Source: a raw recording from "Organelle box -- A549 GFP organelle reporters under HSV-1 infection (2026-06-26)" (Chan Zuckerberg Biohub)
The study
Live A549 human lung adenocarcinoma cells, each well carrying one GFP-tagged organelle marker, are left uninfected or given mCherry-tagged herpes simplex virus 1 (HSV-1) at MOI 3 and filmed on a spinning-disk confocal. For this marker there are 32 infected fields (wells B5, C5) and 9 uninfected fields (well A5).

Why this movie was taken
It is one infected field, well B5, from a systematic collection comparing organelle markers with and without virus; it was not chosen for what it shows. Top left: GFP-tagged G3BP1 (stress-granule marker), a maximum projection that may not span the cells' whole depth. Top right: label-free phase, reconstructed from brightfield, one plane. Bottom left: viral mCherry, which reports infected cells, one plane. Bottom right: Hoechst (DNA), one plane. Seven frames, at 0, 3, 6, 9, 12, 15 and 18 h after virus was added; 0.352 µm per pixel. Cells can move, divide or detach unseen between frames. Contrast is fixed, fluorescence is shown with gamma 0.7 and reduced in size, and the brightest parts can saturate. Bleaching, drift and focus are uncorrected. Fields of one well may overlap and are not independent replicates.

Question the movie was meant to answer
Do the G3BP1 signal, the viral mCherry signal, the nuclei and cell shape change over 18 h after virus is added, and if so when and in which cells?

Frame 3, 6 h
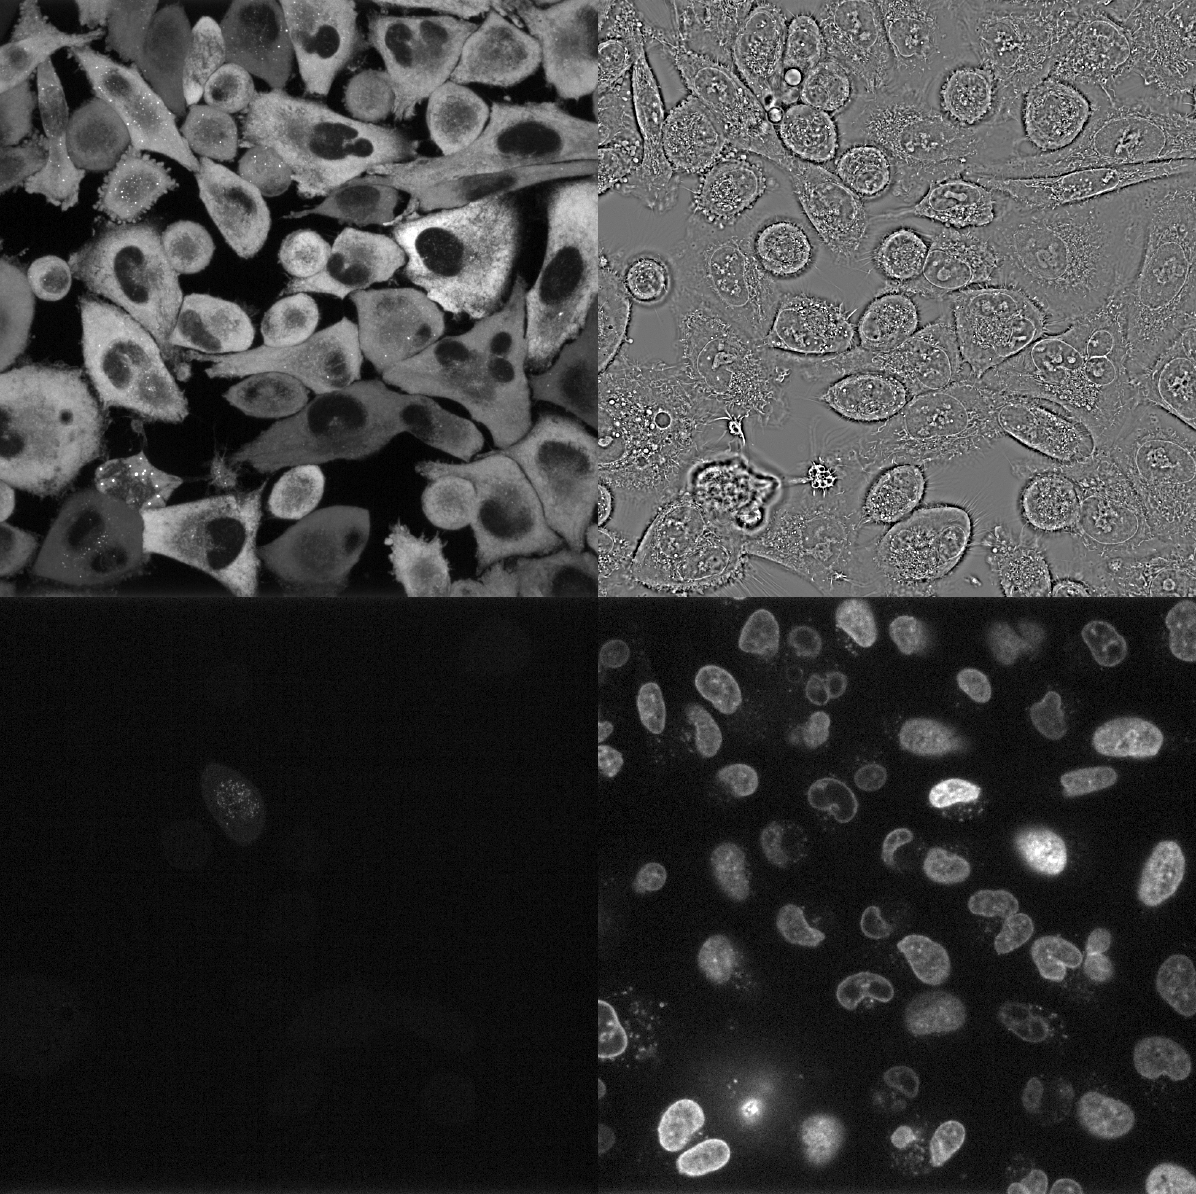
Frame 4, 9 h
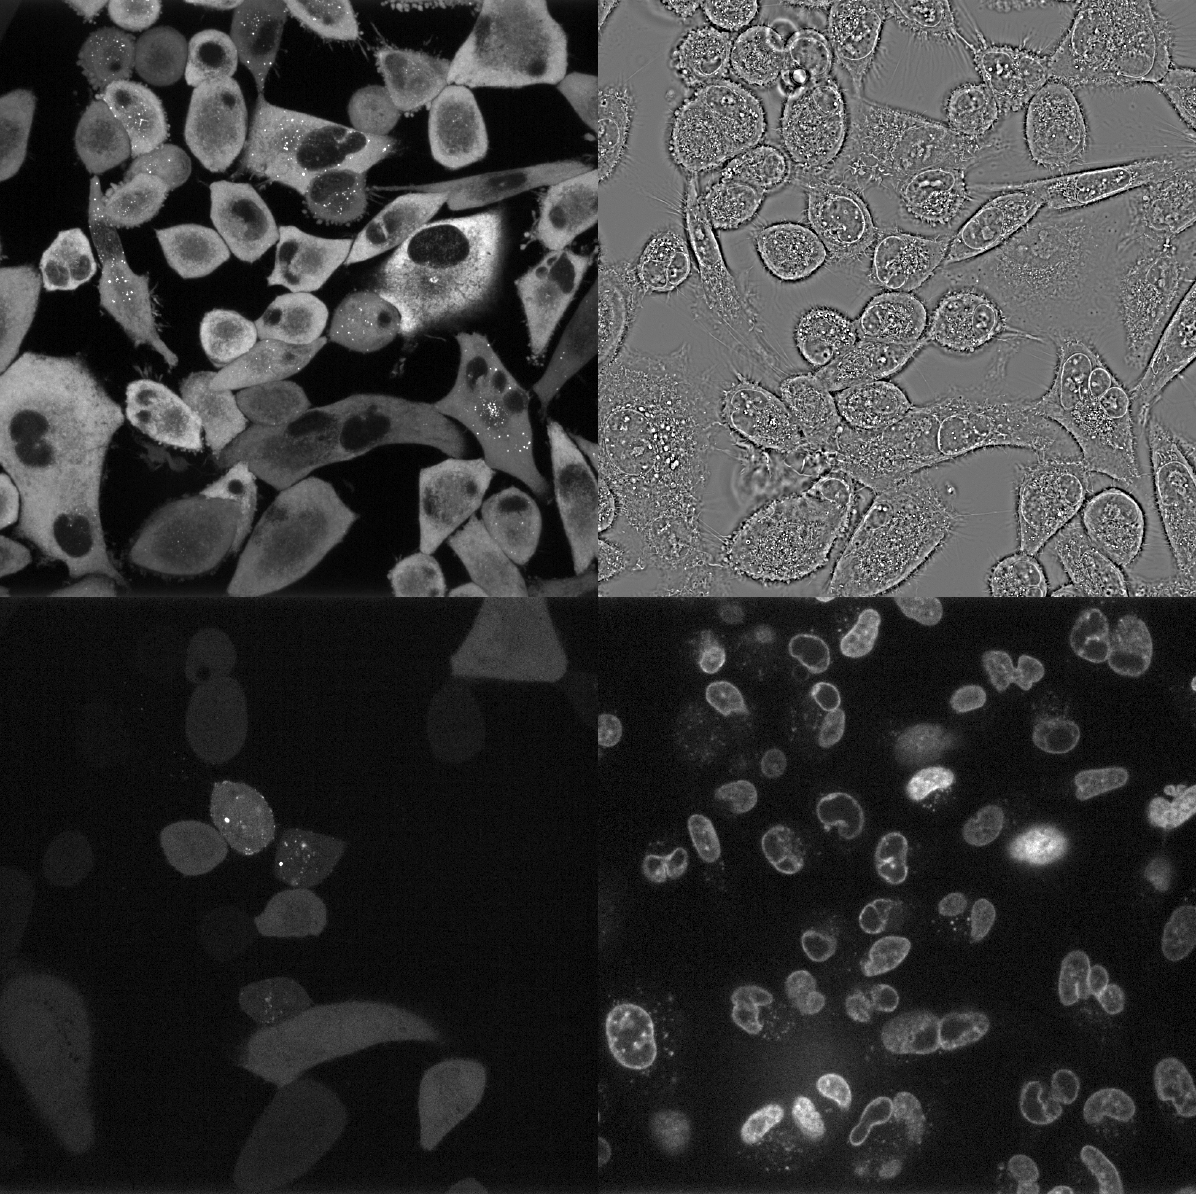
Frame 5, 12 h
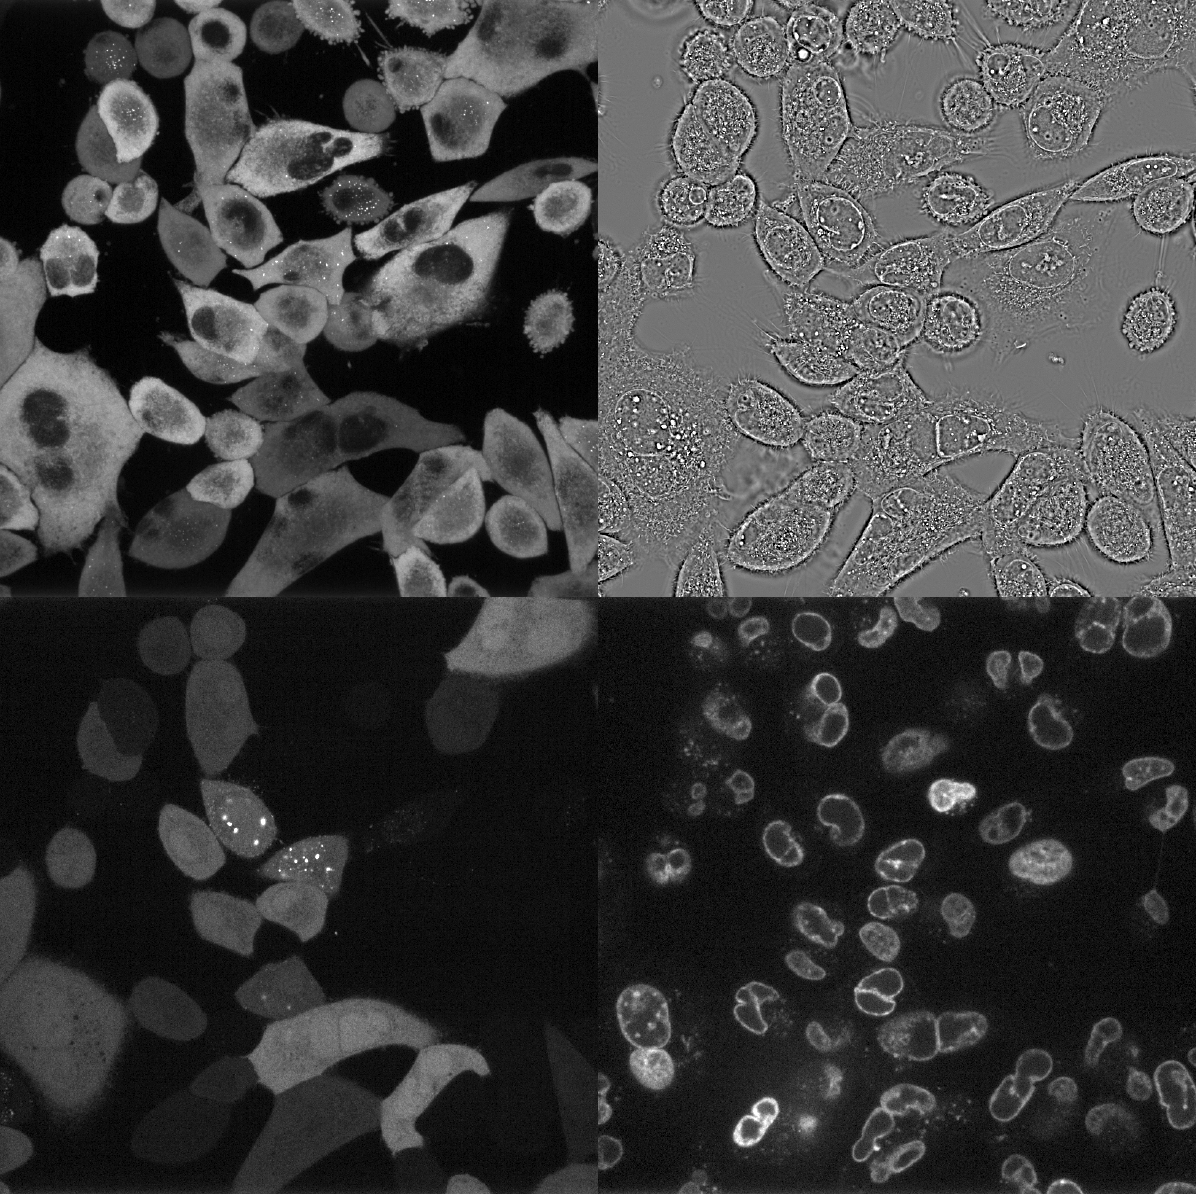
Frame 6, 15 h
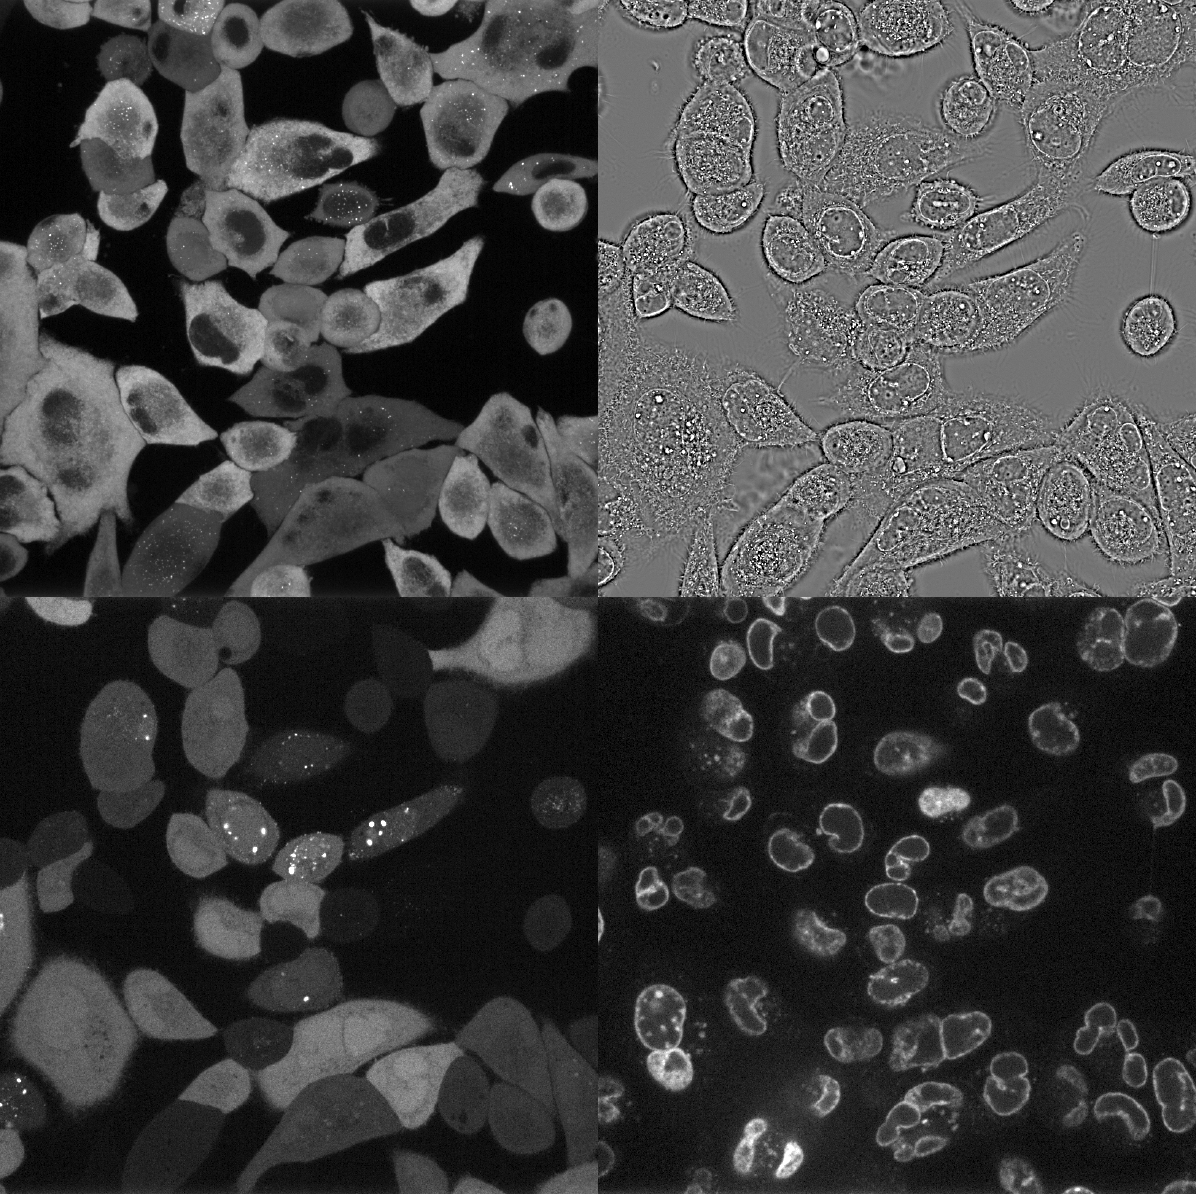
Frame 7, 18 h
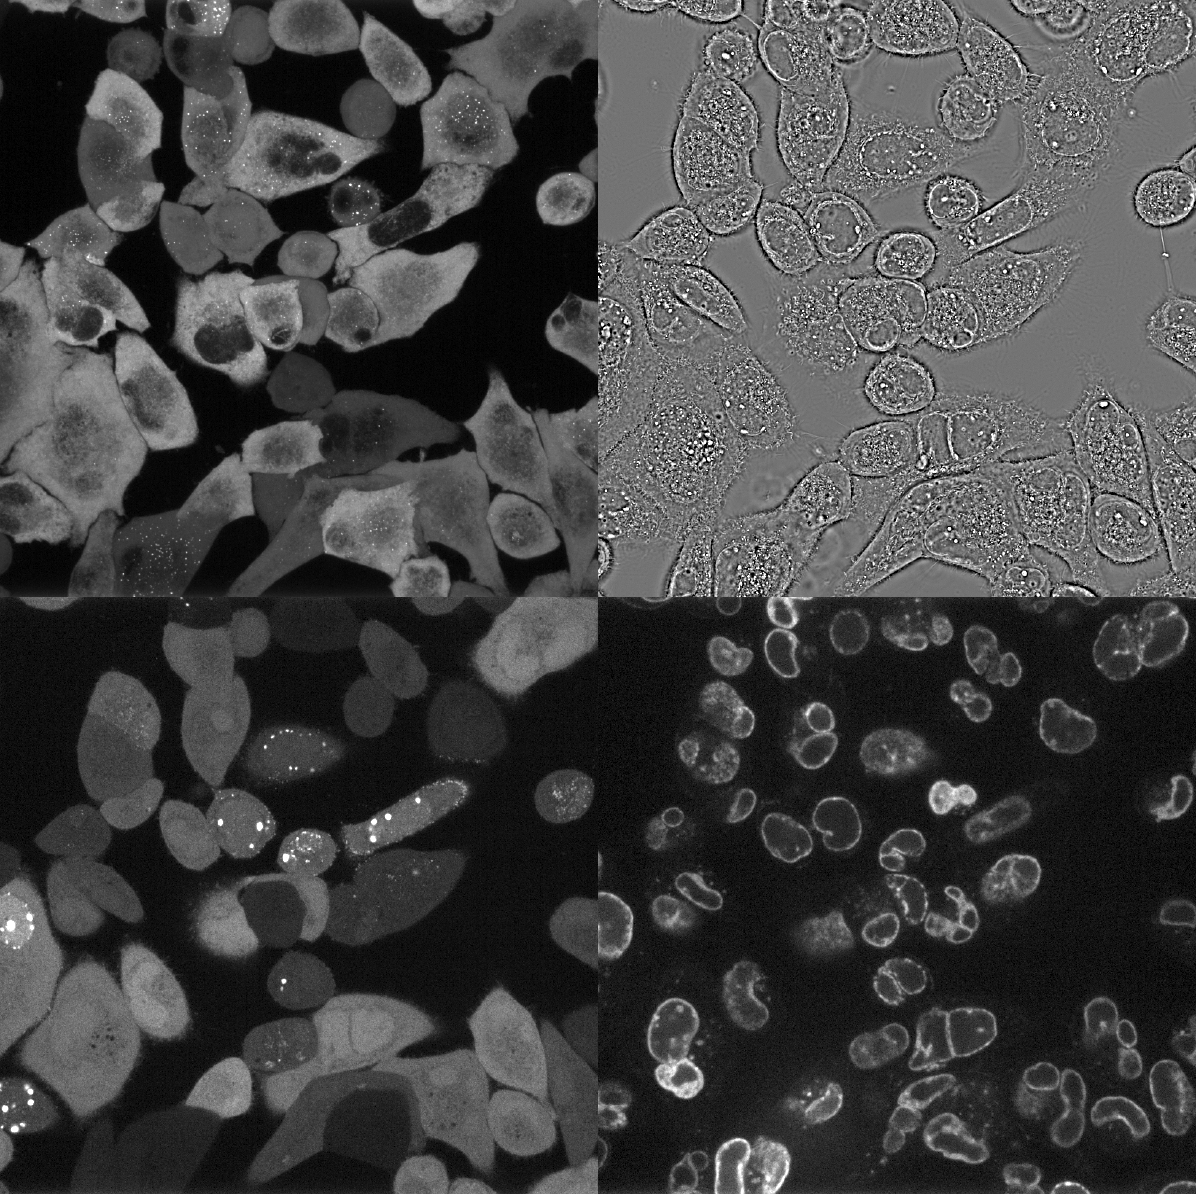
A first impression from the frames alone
G3BP1 granules form before detectable viral reporter and then shrink or vanish as the reporter appears. Both cells are largely diffuse at 6 h and hold about thirty strong granules at 9 h with little or no mCherry. By 12 h the granules are reduced in the first and gone in the second. mCherry follows: puncta from 15 h in the first, diffuse at 15 h and bright at 18 h in the second. HSV-1 is known to restrain PKR signalling, so steady-state studies report few granules. A transient early response that the virus then reverses would fit these frames, but that cause is inferred. An alternative is that translational arrest delays the reporter and recovery releases it. The triangular cell's identity across 9 to 12 h is only probable.

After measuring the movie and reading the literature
Stress-granule protein clumps precede visible viral marker
Nine hours after herpes virus was added, clumps of the stress-granule protein G3BP1 were found in 32 of 129 cell regions without the virus's red marker and in 0 of 74 with it, but later some cells carried both, so clumps do not always vanish when the red marker appears.

The decisive tests of cause could not be run: there is no stain for phosphorylated eIF2α or viral protein, no mutant, and no frame between 3 h steps. What follows is about order and association.

G3BP1 gathers into granules when translation initiation stalls, and HSV-1 carries several proteins expected to prevent this. In both cells the reader named, granules appear before the viral reporter and decline. The triangular cell has 2, 25, 1, 0 and 0 detected granules at 6 to 18 h; its mCherry is at background at 9 h and reaches 31 at 15 h and 77 at 18 h. Its identity across one gap is likely, not certain. The lobed-nucleus cell goes 3, 17, 14, 10, 6: fewer granules, but still present with mCherry.

The wider pattern at 9 h is firmer. Granule-rich regions are 32 of 129 without mCherry and 0 of 74 with it, the same way in four of four infected fields, and 1 of 63 in two uninfected fields. GFP is a projection while mCherry is one plane, so an out-of-focus cell could look falsely negative. Restricting to sharp nuclei leaves 19 of 85 against 0 of 55, and injected spots are recovered similarly in both areas. Projection alone therefore does not produce the exclusion. Uninfected fields do show 7 of 46 granule-rich regions at 0 h, so granules are not specific to infection.

Followed forward, granule cells turned red later than granule-free negative cells: 0, 6 and 9 of 12 against 12, 17 and 18 of 19 at 12, 15 and 18 h. Too few in-focus cells remain to confirm this delay (5 of 5 against 10 of 11 at 18 h), and granule-rich regions are larger.

The reversal claim is weaker. Detector counts fell in nine of nine granule cells that turned red, but two visibly carry granules with mCherry. Five of 19 initially granule-free cells were granule-rich by 18 h, four of them red, so selection explains part of the fall. Several cells keep granules without turning red, and one loses them without doing so.

I read granules as a mark of reporter-negative, probably delayed cells, with frequent but not obligatory loss later. Active viral reversal is possible and untested.

No paper accompanies the record. The nearest HSV paper opened reports suppression of granules; transient granules are known in a picornavirus. The live ordering in HSV-1 is what remains, but a key HSV-1 granule paper could not be opened.

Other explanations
1. A brief early stage that most infected cells pass through, with the reporter simply later. For: the order in the named cells and C5_0 (383,23). Against: only 3 to 18% of regions per infected field are granule-rich at 3, 6 or 9 h, and granule-free negative cells turned positive sooner. A stage shorter than 3 h is untested. About 20%.
2. Stress in uninfected, bystander or dying cells. For: B5_9 (342,198) blebs, has a compact bright nucleus and no reporter; uninfected fields have 7/46 granule-rich regions at 0 h. Against: 9 of 12 tracked granule cells later turn positive; uninfected fields score 1/63 at 9 h. About 20%.
3. Recovery of translation by the cell, with reporter following. Not separable from viral reversal at 3 h steps.
4. Regression to the mean. It explains part of the fall (count means cross), not the 9 h exclusion.
5. Projection and focus. GFP is a maximum projection, mCherry and Hoechst one plane. Granule cells have softer nuclear edges than positive cells (0.155 against 0.177, p=0.02) but the same as granule-free negative cells (0.154, p=0.59). The exclusion survives in-focus selection; the delay could not be retested on enough cells. About 5% for the exclusion, more for the delay.
6. Cell size: granule-rich negative regions are larger. Per-area densities still differ, but size or ploidy could influence both granules and reporter timing; untested.
7. Misidentified triangular cell, about 15%; no effect on the population count.

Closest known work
Nearest HSV paper opened: PMC4810271 (review). It says SGs do not accumulate with HSV-1 strains F and KOS, form late with vhs-defective HSV-1, and that HSV-2 vhs blocks arsenite-induced SGs from 30 min; it raises disassembly of preformed SGs as a possibility. Left as new: spontaneous granules ordered against a reporter in live HSV-1-infected cells.
PMC7550656 (opened; Seneca Valley virus): SGs in about 50% of cells at 4 hpi, then few by 10 hpi. Same transient pattern, different virus, fixed cells.
PMC6570482 (opened): HSV-1 abortively infected cells carry the antiviral programme. Same heterogeneity; the passages read do not report granules.
PMC11998503 (opened): no SG assembly through PRV infection; same mechanism proposed for HSV-1; fixed cells. Differs in outcome.
PMC12011305 (opened in part): ADAR1 loss lets HSV-1 activate PKR/eIF2α, including in A549; the passages returned gave no SG counts.
PMC11083458 (opened): vhs homologues and G3BP1 granules in transfected cells.
PMC6052315 (Burgess and Mohr 2018; HSV-1 VHS and SGs): could not be opened, so novelty is not secure.

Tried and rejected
Whole-field counts at loose thresholds: texture and perinuclear spots dominate and uninfected fields score as high. Field-level granule clusters: noisy; at 0.5 they do not separate infected from uninfected at 0 h.
A lasting anticorrelation of granules and mCherry: rejected, they coexist by 15 to 18 h.
A universal rule that granules are lost at reporter onset: rejected, at most 7 of 9 by eye.
A reporter delay independent of focus: not established, 2 and 5 granule cells left after in-focus selection.
Detection bias by spot injection and focus bias by nuclear edge sharpness: neither removes the 9 h exclusion. GFP saturation is low from 6 h on (0.06% of pixels or less). The tracker loses fast cells such as the triangular one.

